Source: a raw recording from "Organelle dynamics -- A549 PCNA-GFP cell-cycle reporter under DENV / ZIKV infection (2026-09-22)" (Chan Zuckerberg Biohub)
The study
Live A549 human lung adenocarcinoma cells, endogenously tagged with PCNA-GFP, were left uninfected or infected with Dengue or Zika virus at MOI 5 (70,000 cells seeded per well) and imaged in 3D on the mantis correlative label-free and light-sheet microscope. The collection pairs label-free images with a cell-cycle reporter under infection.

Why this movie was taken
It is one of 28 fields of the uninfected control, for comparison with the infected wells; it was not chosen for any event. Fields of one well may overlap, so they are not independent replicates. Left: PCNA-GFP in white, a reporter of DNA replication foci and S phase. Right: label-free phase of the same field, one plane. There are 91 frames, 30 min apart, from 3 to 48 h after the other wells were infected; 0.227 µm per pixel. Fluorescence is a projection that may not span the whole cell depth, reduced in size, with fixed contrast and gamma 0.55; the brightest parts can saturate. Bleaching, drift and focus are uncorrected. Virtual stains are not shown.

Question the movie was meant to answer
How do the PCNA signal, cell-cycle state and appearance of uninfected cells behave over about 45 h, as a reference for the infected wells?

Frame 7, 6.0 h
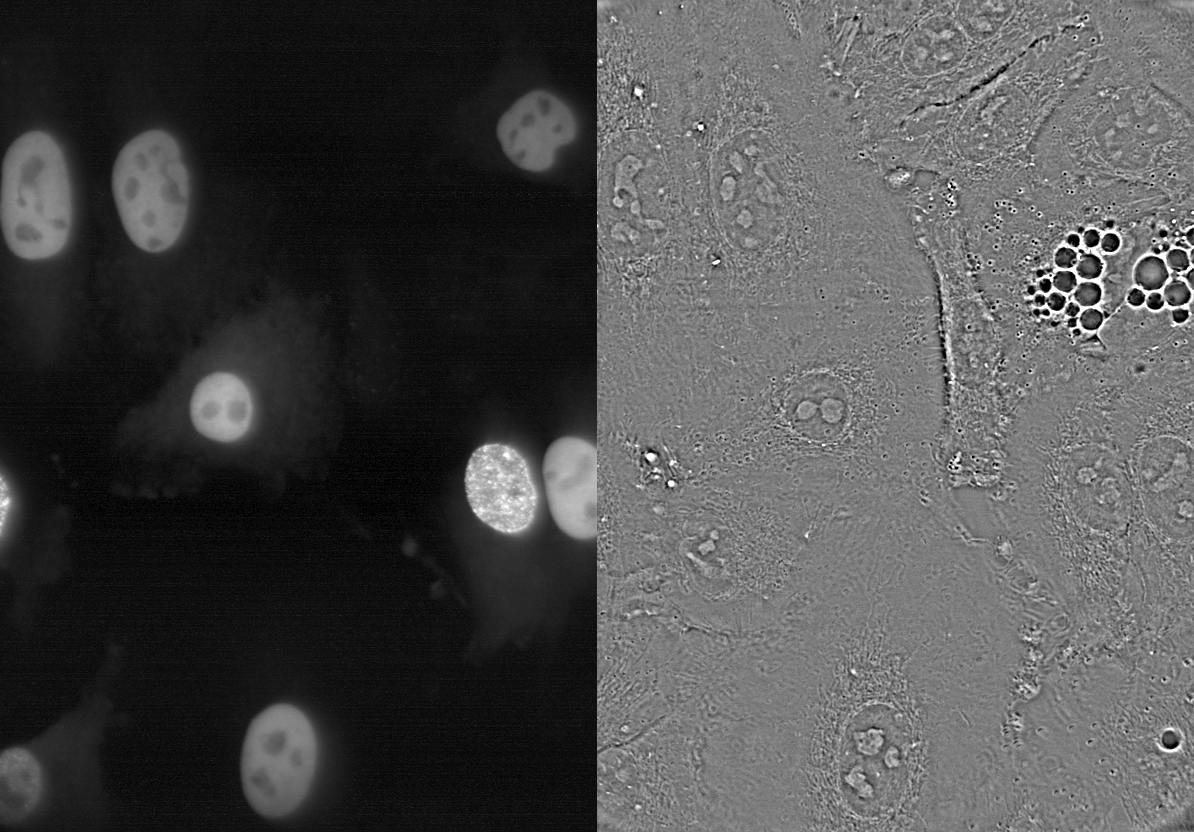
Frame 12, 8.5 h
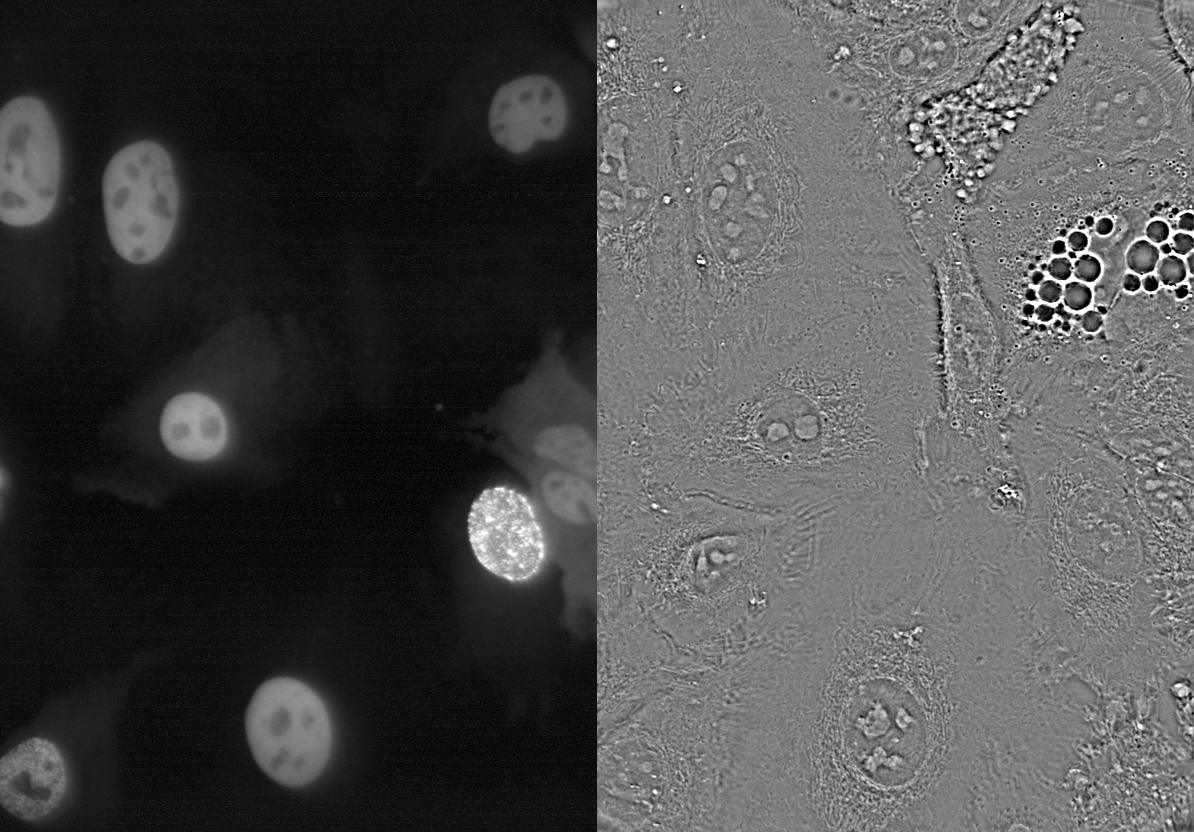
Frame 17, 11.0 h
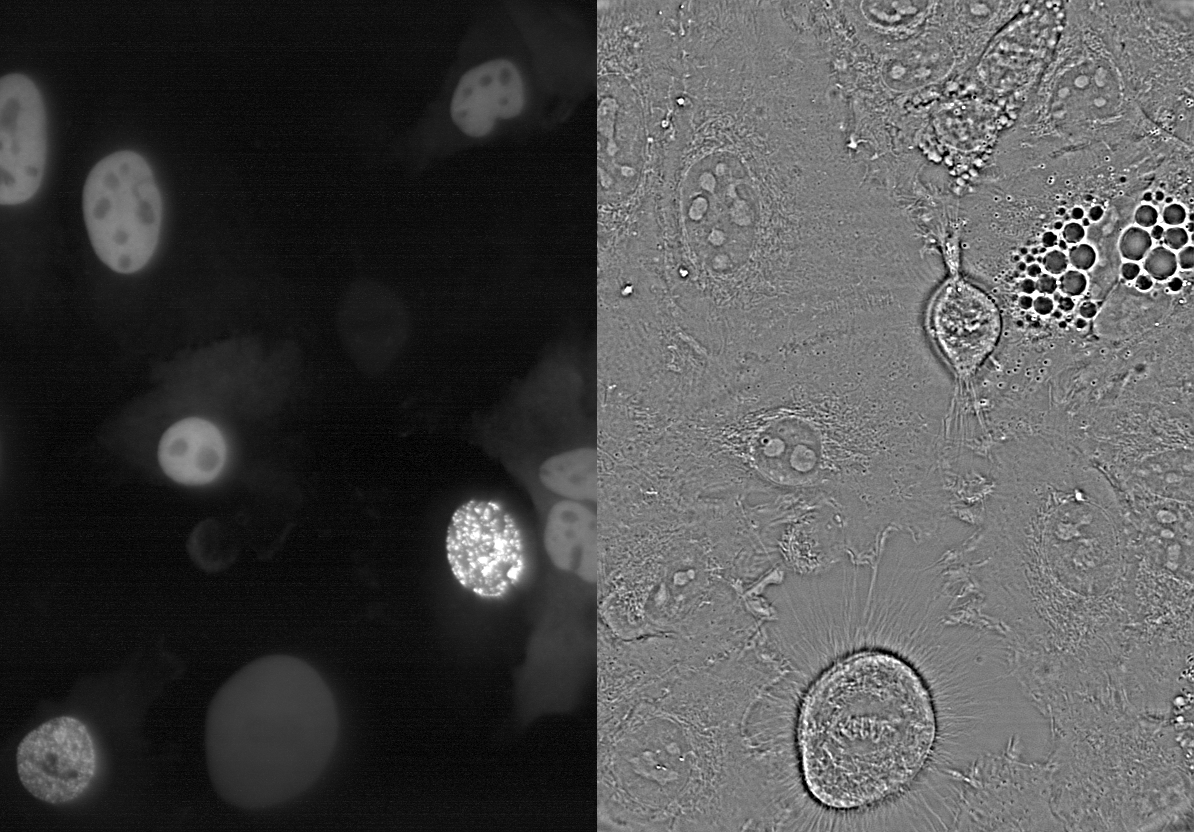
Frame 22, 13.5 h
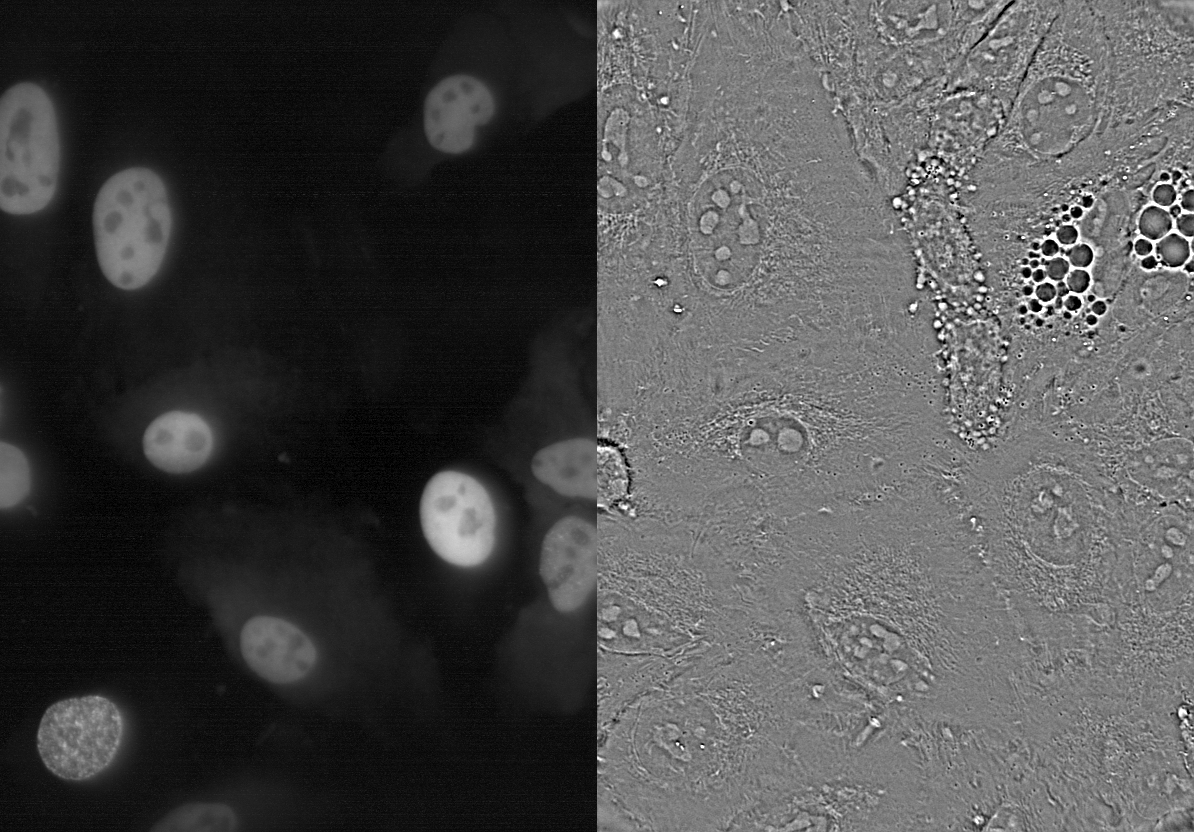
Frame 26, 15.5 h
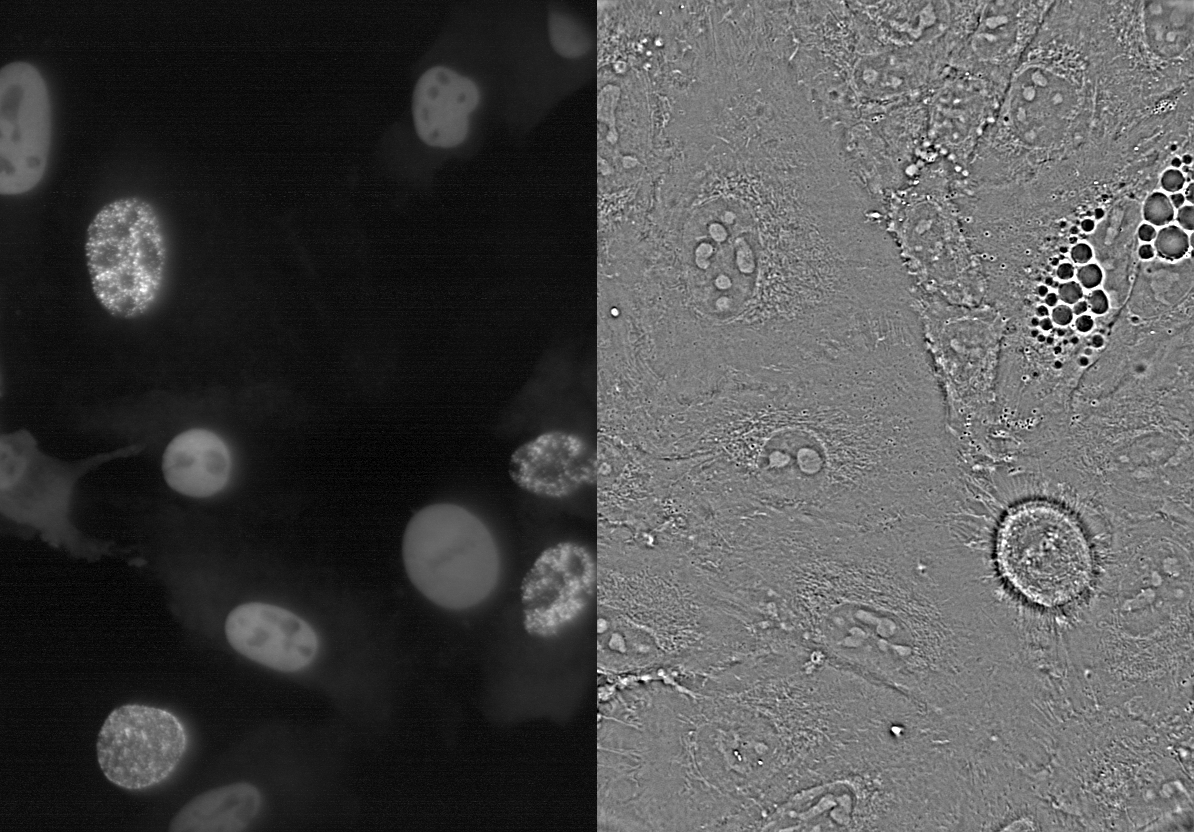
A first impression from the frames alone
G2 length seems to run in families: mother-daughter rank order may be kept across four lineages. Seen, by lineage tracing: lower-corner mother about 1-2 h, its daughter about 1-1.5 h; marginal mother about 2 h, daughters about 2-2.5 h; former neighbour 2-3 h, daughters about 3.5-4 h; lowest cell about 5-6.5 h, and its oval daughter, free of bulk foci soon after 40 h, still has an intact smooth nucleus at 48 h (about 7 h or more). The notes called one lineage too few, but together the families suggest the same order in both generations. Inference: a heritable state such as carried-over replication stress, cyclin B/CDK1 set-point, checkpoint tone or ploidy could set G2 length. G1 shows no such resemblance here. Four families at 30 min sampling is weak evidence; the marginal mother's mitosis was mostly off-field and the first two values are close.

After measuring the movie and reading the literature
G2 length in families: suggestive, not established
In one movie of lung cancer cells, mothers that waited longer between finishing DNA copying and dividing mostly had daughters that also waited longer, but nine further families from four other fields did not confirm this reliably.

The decisive test went only part way: nine families outside the discovery movie gave a positive but insignificant mother-daughter correlation in G2 length (rho 0.48, p 0.09), and the 28-field test could not be run.

G2 was taken from the last PCNA replication focus to envelope breakdown, when PCNA-GFP floods the rounded cell. A focus score separates S from G2 well; the main-movie lineages and several others were followed through mitosis in crops.

In the main movie the first reader's durations hold. The corner mother and one daughter each spent about 1.5 h in G2. The marginal mother spent 1.5-2.5 h and her two daughters 2-2.5 h. The former neighbour spent 3 h and both daughters 4 h. The lowest cell spent 6.5 h, and her oval daughter was still focus-free and intact after 7.5 h. The two long families rank above the two short ones; the order of the short two is within error and swaps at one focus threshold. Four families give at best p of about 0.04, after the pattern was seen. G1 resemblance cannot be tested between generations, since no G1 of these four mothers was filmed whole.

Across nine further control families, mother and daughters lay on the same side of the median in four, opposite sides in three, and on the median in two. Within-field shuffling gave p 0.11-0.22, and merging two probable sister mothers gave rho 0.35, p 0.19. Counter-examples are plain: a 1.5 h mother had daughters of 4 and 2 h, and a 3 h mother had two of 2.5 h. Pooling all 13 gives rho 0.72, p 0.003, but includes the families that raised the idea. The Zika field gave none.

G2 did not follow PCNA brightness, nuclear area, clock time or intermitotic time. The projection may miss a deep last focus, which could shift G2 by a frame and reorder the short families, but not create a 6.5 h G2. The 45 h film excludes slow mothers and slow daughters, and censoring is known to bias such correlations (PMC7018508).

I put a real, modest resemblance at about 50%. It would fit known work in which phase lengths are correlated between sisters yet independent of each other (PMC6423720). That paper compares mother G2 with daughter G1; mother G2 against daughter G2 is what would be left as new, and it is not established here. Replication stress, cyclin B/CDK1, checkpoint tone and ploidy are untested. About 24 families might settle a correlation of 0.5, about 68 one of 0.3.

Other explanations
1. Chance and post-hoc selection in four families: about 45%. For: at best p 0.04, held-out p 0.09-0.22, two of four families within error. Against: the held-out direction is positive at every threshold tried (0.39-0.48).

2. Censoring: likely present, size and sign unknown. Only mothers dividing early and daughters finishing by 48 h count. The 3.5 h and 4.5 h mothers seen in 0008 and 0112 gave no complete second G2.

3. Shared field, clone or drift: about 10% as main cause. Daughters average 0.5 h longer than mothers (Wilcoxon p 0.012, 13 families not all independent). Shuffling only within fields leaves the pooled result (p 0.005-0.016), against a pure field effect, but that pool is led by the main movie.

4. Focus detection, projection or tracking: under 10% for the overall pattern, but enough to reorder the corner and marginal families. A focus outside the projected depth would lengthen apparent G2 by a frame or so, not by hours.

5. General slow cycling: about 15%. In the main movie total cycle has a similar order (23.5, about 26, about 29, over 37 h); over 20 daughters with complete cycles G2 and intermitotic time are uncorrelated (rho 0.13).

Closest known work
Nearest: PMC6423720 (opened; Chao 2019). Three human cell types, G1/S/G2/M durations; phases uncoupled within a cell but correlated between sisters, and described as 'both inherited and independent'. It tests mother G2 against daughter G1 and finds no coupling. Same: phase-specific inheritance. Left as new: mother G2 against daughter G2, absent from the passages I read, and A549; neither is established here.

PMC7018508 (opened; Kuchen 2020): lineage trees, inherited cycle progression, rapidly decaying ancestral correlations; shows that censoring biases mother-daughter correlation. Different: whole cycle, not G2.

PMC12271079 (opened; 2025 model): inherited transcription rates and lineage correlations of cycle and phase times. Different: a G1 and S-G2-M model.

PMC5077699 (opened): G2 variable, mitosis insulated. No family test in the passages read.

PMC5364389 (abstract only): S-phase damage raises p21 in mother G2 and daughter G1. The effect is on G1.

PMC9822260 and PMC6299096 (listing only): lineage patterns of interdivision time.

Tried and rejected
Came out against or gave no support: held-out correlation not significant; median split 4 same/3 opposite/2 on median; sister ICC not significant; main-movie order lost at threshold 0.19; marginal mother scored 1.5 h ties two families.

Failed or unusable: threshold 0.45 crashed because some tracks had no focus frame above it. Automatic scoring of mother 5M1 is contaminated by its touching neighbour (0.5 h by metric, 1.0 h by eye; the eye value is used). Phase overlap test had no power (control 0.09). PCNA overlap maxima were 0.54-0.87 against a control of 0.93, so small overlaps are not excluded; by eye the fields differ. Zika field had no usable family.

G2 against PCNA level, nuclear area, intermitotic time and clock time: all near zero.

Power: about 24 families needed for rho 0.5, about 68 for rho 0.3.

Scoring was not blinded to lineage, and the family list was compiled by eye from contact sheets.

